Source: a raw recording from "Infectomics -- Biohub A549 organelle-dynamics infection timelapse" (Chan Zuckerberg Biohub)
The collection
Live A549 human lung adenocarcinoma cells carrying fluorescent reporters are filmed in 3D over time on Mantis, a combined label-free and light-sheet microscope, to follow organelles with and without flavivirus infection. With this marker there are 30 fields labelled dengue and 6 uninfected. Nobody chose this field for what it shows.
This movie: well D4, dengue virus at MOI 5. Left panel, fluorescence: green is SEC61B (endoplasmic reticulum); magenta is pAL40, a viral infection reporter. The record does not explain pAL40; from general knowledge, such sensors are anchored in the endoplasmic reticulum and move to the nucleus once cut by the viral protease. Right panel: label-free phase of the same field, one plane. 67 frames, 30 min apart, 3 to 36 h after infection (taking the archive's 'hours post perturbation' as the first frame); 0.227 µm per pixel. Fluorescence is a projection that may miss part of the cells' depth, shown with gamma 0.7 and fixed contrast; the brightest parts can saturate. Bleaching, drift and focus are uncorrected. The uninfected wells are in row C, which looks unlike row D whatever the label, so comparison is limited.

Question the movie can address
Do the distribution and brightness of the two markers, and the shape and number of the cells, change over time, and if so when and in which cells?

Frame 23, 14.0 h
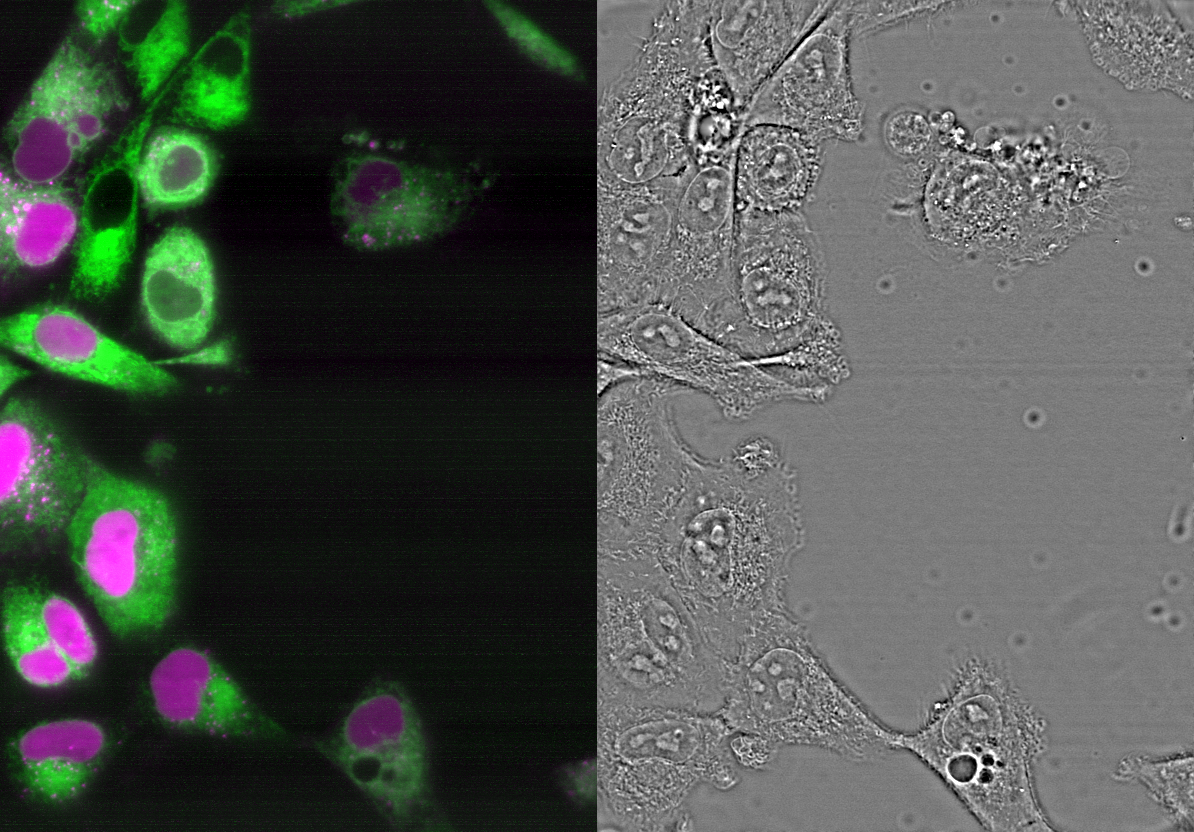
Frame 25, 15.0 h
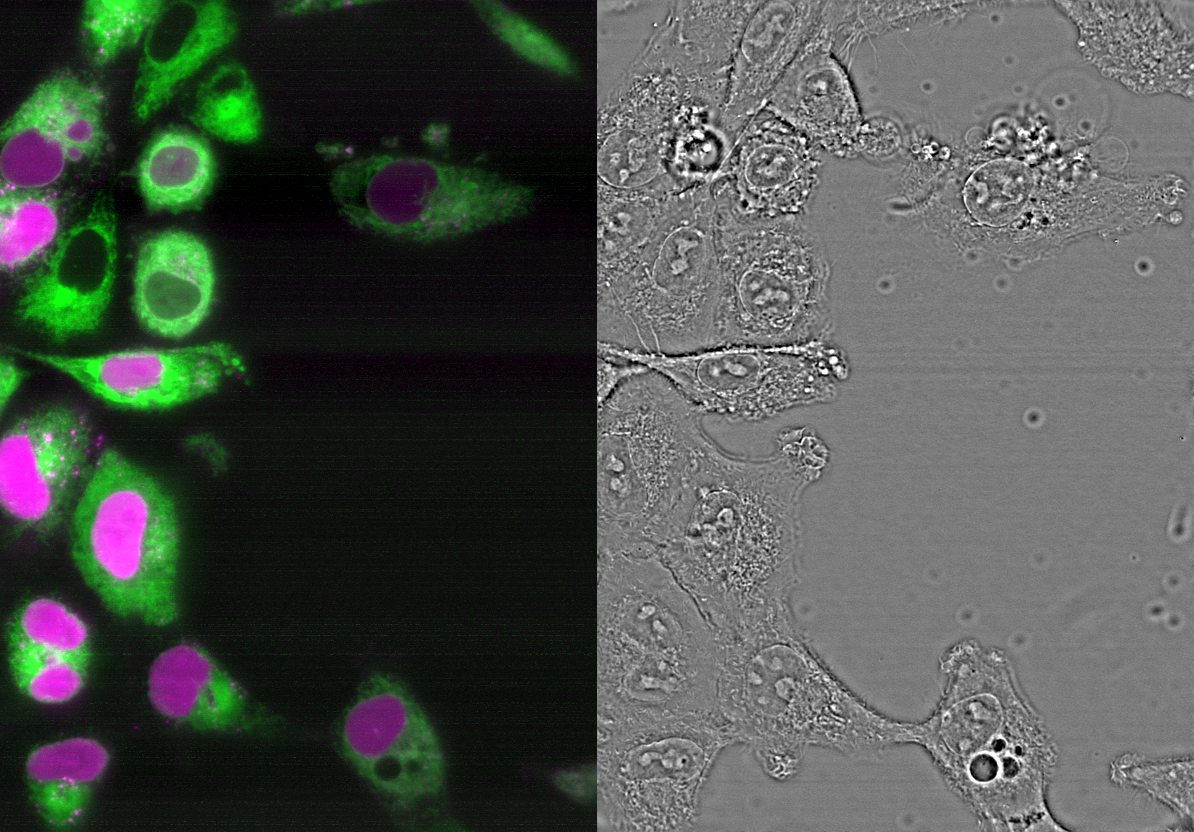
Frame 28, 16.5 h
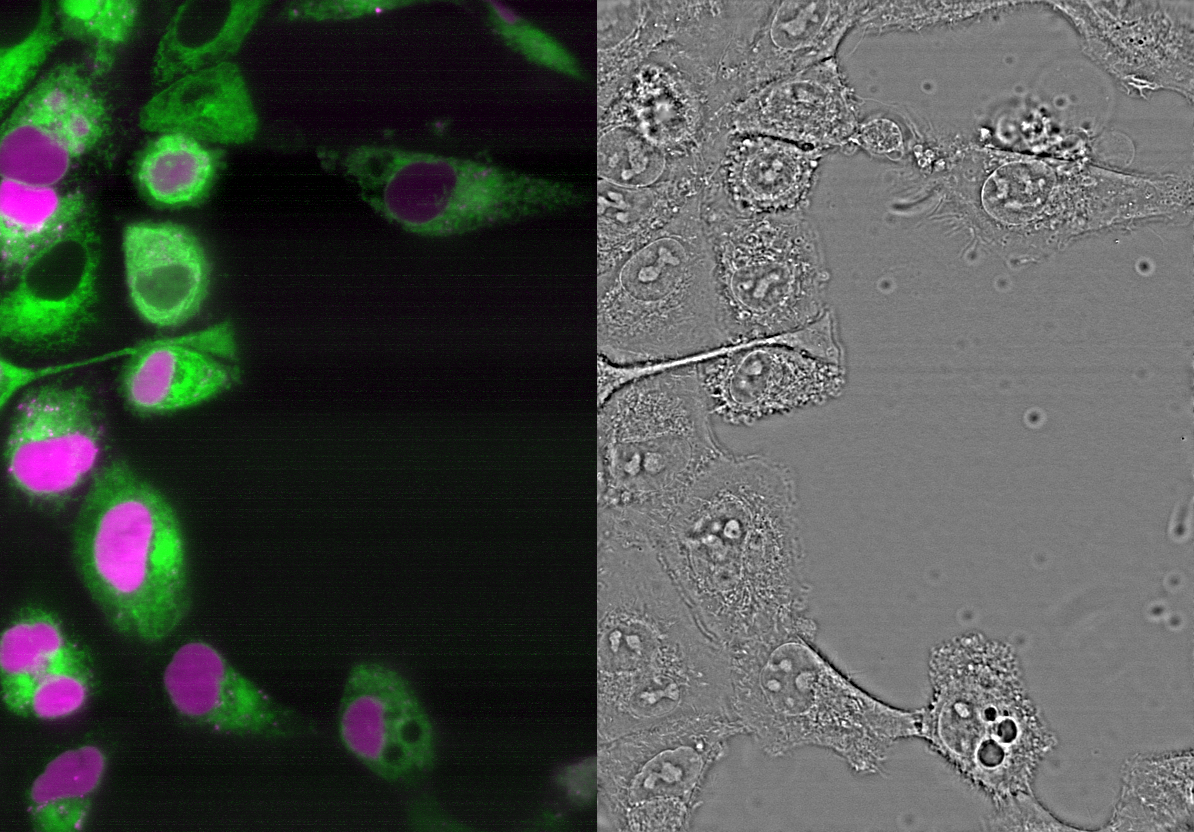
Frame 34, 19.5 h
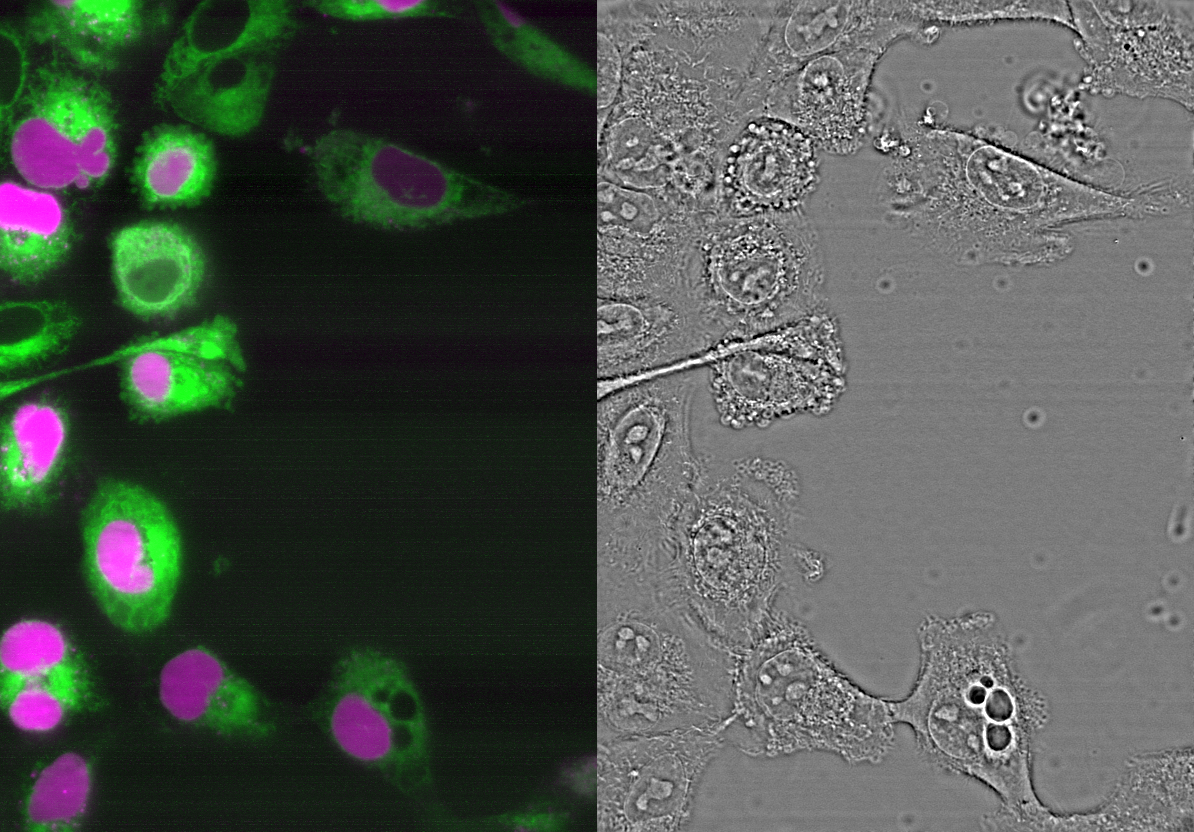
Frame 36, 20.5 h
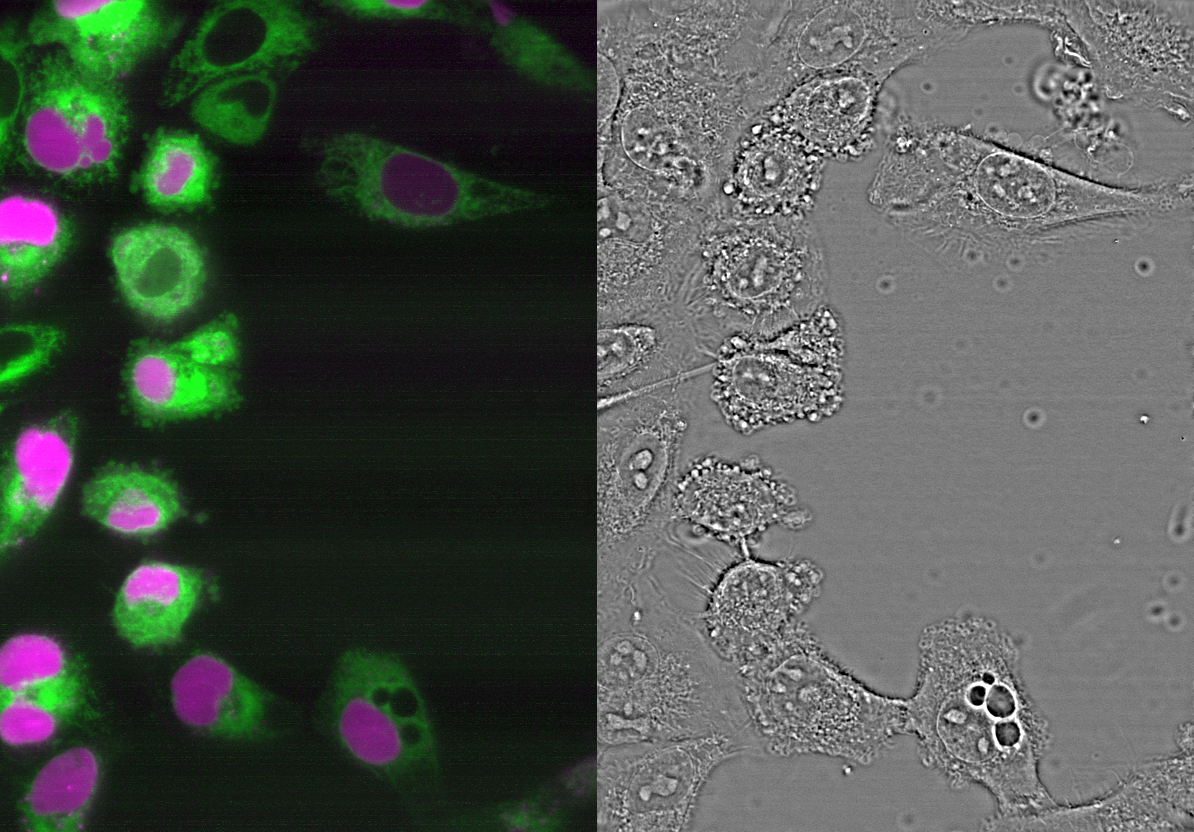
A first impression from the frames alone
A nucleus-free cell outpost stays anchored for about 13 h while its ER supply thread empties and refills. Seen in frames: after the neighbour's body withdraws at 13-14 h, its tip stays as an SEC61B-filled fan. The thread carries SEC61B through 19.5 h, loses visible SEC61B at 20.5 h while still continuous in phase, carries it faintly at 21.5-23.5 h and at 26.5 h, and disappears with the fan by 27.0 h. Inference: a remote domain may hold ER with only intermittent membrane continuity, perhaps anchored by adhesion to its sister as well as to the substrate. The two cells are sisters from the 5.5 h division, so a late mitotic link should also be considered, although they were broadly apposed beforehand.

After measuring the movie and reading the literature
A stranded cell tip on a flickering thread
In one case, a cell moved away from its sister but left its nucleus-free tip behind for about 13 hours on a thin thread; a marker of internal membranes vanished from the thread and came back, mostly when the whole thread faded and sharpened, so a true break and repair of those membranes is not shown.

Limits first. Membrane continuity was not and cannot be tested here: there are no raw stacks, photobleaching or membrane marker. The projection may miss part of the depth and phase is one plane, so local vertical movement could produce the key dips.

What is seen, in one cell. A cell divides at about 5.5 h and its daughters lie side by side. From 11 to 13 h the upper one leaves to the left, but its right-hand tip stays as a nucleus-free fan filled with SEC61B, joined to it by a thread. At 15-16 h fan and sister overlap, so continuity there is inferred. The fan is present from 13.0 to 26.5 h and gone with the thread at 27.0 h. The first reader's description stands, with one more dip.

The thread's ER. SEC61B rises to about 110 grey levels at 17.5 h, is at background at 20.5-21.0 h, returns at 21.5, dips at 22.0, and is clear at 22.5-23.5 h; a second trace agrees. Later signal is near detection or beaded.

What it means. The reader inferred intermittent membrane continuity. Both clear dips coincide with fading of the thread in phase: from 182 to 62 at the first, from 131 to 82 at the second (rho 0.90). Field and focus are steady, so the change is local: thinning and refilling, or vertical movement. Phase width does not decide. Against this reading, at 24.0 h phase stays strong while SEC61B falls about fivefold, so ER content per thread does vary. Supply is not shown either: fan SEC61B is flat across the first dip but falls from 128 to 90 and recovers at the second, which fits movement of the whole structure as well as anything else.

Repeats. 1 of 5 other movies has a stranded ER-bright tip: in D3 a process thins, its ER breaks into beads in a thread still seen in phase, and a remnant persists. Its ER does not refill, so refilling is 1 of 2 threads. The other four movies were sampled and showed none noticed; row C is too sparse as control. Nothing links this to dengue.

Literature. Nearest opened is PMC4063953, with PMC7842913: failed rear retraction, elongation and fragmentation. ER tubules can break when stretched (PMC6876568). What is left as new is one thread whose ER signal comes and goes, cause untested. It is a well-resolved case of a known kind.

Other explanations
1. True ER discontinuity, later restored, inside an intact thread. For: the 24.0 h dissociation; beaded ER at 26.0 h; in D3 frames 35-38 about a third of the traced path lacks SEC61B above background (33-39%; part of that path may be off the thread). Against: both clear dips (20.5-21.0 and 22.0 h) coincide with loss of phase; D3 ER does not refill; a single fine tubule may be below detection; the signal after 24.0 h is weak. About 15%; loss alone late in the thread's life is likelier.
2. Thread leaves the imaged depth. For: it passes over the sister's shoulder, shifts 5-12 px between some frames, global focus is steady, and the fan dips with it at 22.0 h. Against: no clear phase broadening (FWHM 3.3, 3.0, 3.3, 3.9, 2.9 px at frames 36-40); position does not predict SEC61B (rho -0.33, p 0.25). About 35%.
3. Late mitotic bridge: about 5%; daughters were broadly apposed for hours and the fan is a withdrawn tip.
4. Fan is a lobe of the sister: about 7%; it exists apart from her at frames 21-23 and vanishes with the thread.
5. Global drift, defocus or bleaching: rejected (signal returns).
6. Dengue-specific effect: not testable.

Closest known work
Nearest: PMC4063953 (opened, passages): time-lapse of endothelial cells infected with a Bartonella mutant; cells move forward, cannot retract the rear, elongate, and fragment, with a thin connection to the cell body. Same: stranded trailing part on a thin connection. Differs: bacterial effector, endothelial cells, no ER marker in the passages read. Left as new: the ER signal coming and going in such a thread, in one cell.
PMC7842913 (opened): BepC-expressing cells drag tails and fragment because rear adhesions persist. Same morphology, with a mechanism; no ER flicker in the passages read.
PMC6876568 (opened): elongating ER tubules undergo reticulon-driven fission, balanced by atlastin fusion. Same: a way for stretched ER to break. Differs: seconds, within spread COS-7 cells, flies and in vitro tubes.
PMC11762852 (opened): ER transfer between prostate cancer cells. Differs: transfer, not a stranded tip.
Not opened: PMC10397319 and PMC9950420 (migrasomes on retraction fibres) and PMC12341899 (migration of enucleated cells).

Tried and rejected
Global drift, focus and debris contrast as causes: flat. Phase-profile broadening as a defocus test: inconclusive. Sideways position versus SEC61B: rho -0.33, p 0.25. Peak times width of phase versus SEC61B: rho 0.61, weaker than peak alone at 0.72. Line fit checked on thread-free frames 49-50 (0.4, 0.2) and visibly filled frames 28-34 (47-111). Parallel-shifted null paths are contaminated by neighbouring cells. Fixed fan ROI is contaminated by neighbours after 27 h and partly clipped at 17-22 h. D3 trace partly off the thread. Artefact of handling: the fluorescence is a projection that may miss depth and phase is one plane, so vertical movement could dim both and produce the dips; gamma, 8-bit scaling and downsizing could hide a thin ER tubule. Bleaching cannot explain a return.

